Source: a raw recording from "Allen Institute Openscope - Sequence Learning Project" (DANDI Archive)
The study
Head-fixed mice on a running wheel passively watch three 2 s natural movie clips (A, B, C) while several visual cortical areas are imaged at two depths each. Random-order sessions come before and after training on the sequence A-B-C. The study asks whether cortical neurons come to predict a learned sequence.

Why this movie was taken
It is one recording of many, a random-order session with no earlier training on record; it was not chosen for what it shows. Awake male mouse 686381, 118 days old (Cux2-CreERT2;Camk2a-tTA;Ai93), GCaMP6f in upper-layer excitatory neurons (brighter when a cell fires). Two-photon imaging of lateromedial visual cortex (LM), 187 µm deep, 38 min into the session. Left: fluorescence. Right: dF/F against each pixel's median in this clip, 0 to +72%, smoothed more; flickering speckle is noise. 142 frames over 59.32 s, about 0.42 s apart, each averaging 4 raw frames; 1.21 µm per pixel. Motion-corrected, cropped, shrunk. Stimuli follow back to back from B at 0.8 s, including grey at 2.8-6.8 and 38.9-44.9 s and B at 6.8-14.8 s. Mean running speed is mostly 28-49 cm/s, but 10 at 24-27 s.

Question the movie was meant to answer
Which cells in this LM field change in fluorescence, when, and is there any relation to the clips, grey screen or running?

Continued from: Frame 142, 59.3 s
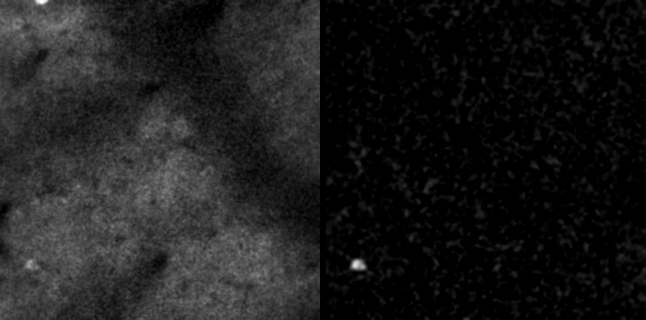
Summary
In LM layer 2/3, small groups of excitatory neurons fire brief bursts one after another, and GCaMP6f reports the calcium. Each clip has its own order. In B, a left-central cell with a process lights 0.1-0.6 s in, a structure beside the bright upper-edge neuron at 0.5-1.2 s, and a left-edge soma with a bottom-edge cell near clip end (2.5, 8.4-8.8, 10.5, 12.6, 14.7, 30.7, 38.7, 46.7 and 56.8 s). In C, an upper soma leads, then the bottom-left cell, the structure beside the vascular gap at 1.0-1.1 s and a late group at 1.6-1.9 s (after 18.8, 20.8, 46.9 and 52.9 s, and partly after 24.9 s). In A, a soma left of the lower centre and two others fire 0.3-0.8 s in, and a left-central cell at about 1.6 s (16.4, 34.5, 52.6 and 58.5 s). Most cells dim within a second, as expected when firing stops and calcium is cleared.

Grey quiets nearly all of them, but a lower-left soma fires at each change from a clip to grey, and the upper-edge neuron bursts 1-2 s into most grey periods.

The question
Largely answered for clips and grey. Activity of about 44 structures, compared at matching phases, identifies all 19 fully recorded clip presentations correctly when each is held out. C recruits most: about 5 active structures per frame, against 3.0 in B, 2.3 in A and 0.8 in grey. The lower-left soma fires in 8 of 8 clip-to-grey changes, after A, B and C, and never when grey continues or during a clip. The upper-edge neuron bursts in 5 of the 7 grey periods that run to their end and starts no burst elsewhere.

Running is poorly tested, because speed was mostly 28-49 cm/s; across 3 s bins it is not clearly related to the number of active structures. During the slow stretch near 24-27 s, C's bottom-left cell and late group still fired strongly, but the structure beside the vascular gap almost failed (dF/F 0.17, against 0.7-0.95 in the other Cs). In a next-day recording of the same field, after a training session and with the mouse almost still, many of the A, B and C cells and the lower-left soma kept their preference and timing, though the B onset cell was nearly silent and the gap structure was strong only once, in grey. Fast running is therefore not required for most. Nothing here tests learned prediction.

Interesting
1. The upper-edge neuron is bright at rest and bursts 1-2 s into grey, then stays high until the movie returns. Its signal re-rises within both long greys (5.9-6.7, 41.7 and 44.2 s) and more than halves within about 0.8 s at 45.9-46.7 s, so continued firing explains the plateau better than slow calcium clearance. It might signal the loss of the movie, or running without matching visual flow; it did not burst in grey in the next-day recording with the mouse almost still, but that day also followed training. Confidence is moderate for a link to grey, low for running. Many grey periods at varied speeds, on one day, would separate these.

2. The lower-left soma fires 0.2-0.9 s into grey only when a clip has just ended. It might respond to the fall in contrast or motion, or to a luminance step. Confidence in the response is high, in its cause low. Freezing the clip, and luminance steps without a clip, would test this.

3. The diffuse background falls by about 2-10% near 1 s into several Cs and is lowest in grey. Shared neuropil input may fall then, but dark vessel shadows change by a similar absolute amount, so screen light or out-of-focus fluorescence could contribute. Confidence in the drop is moderate, in a neural cause low. Recording with the laser blocked would test this.

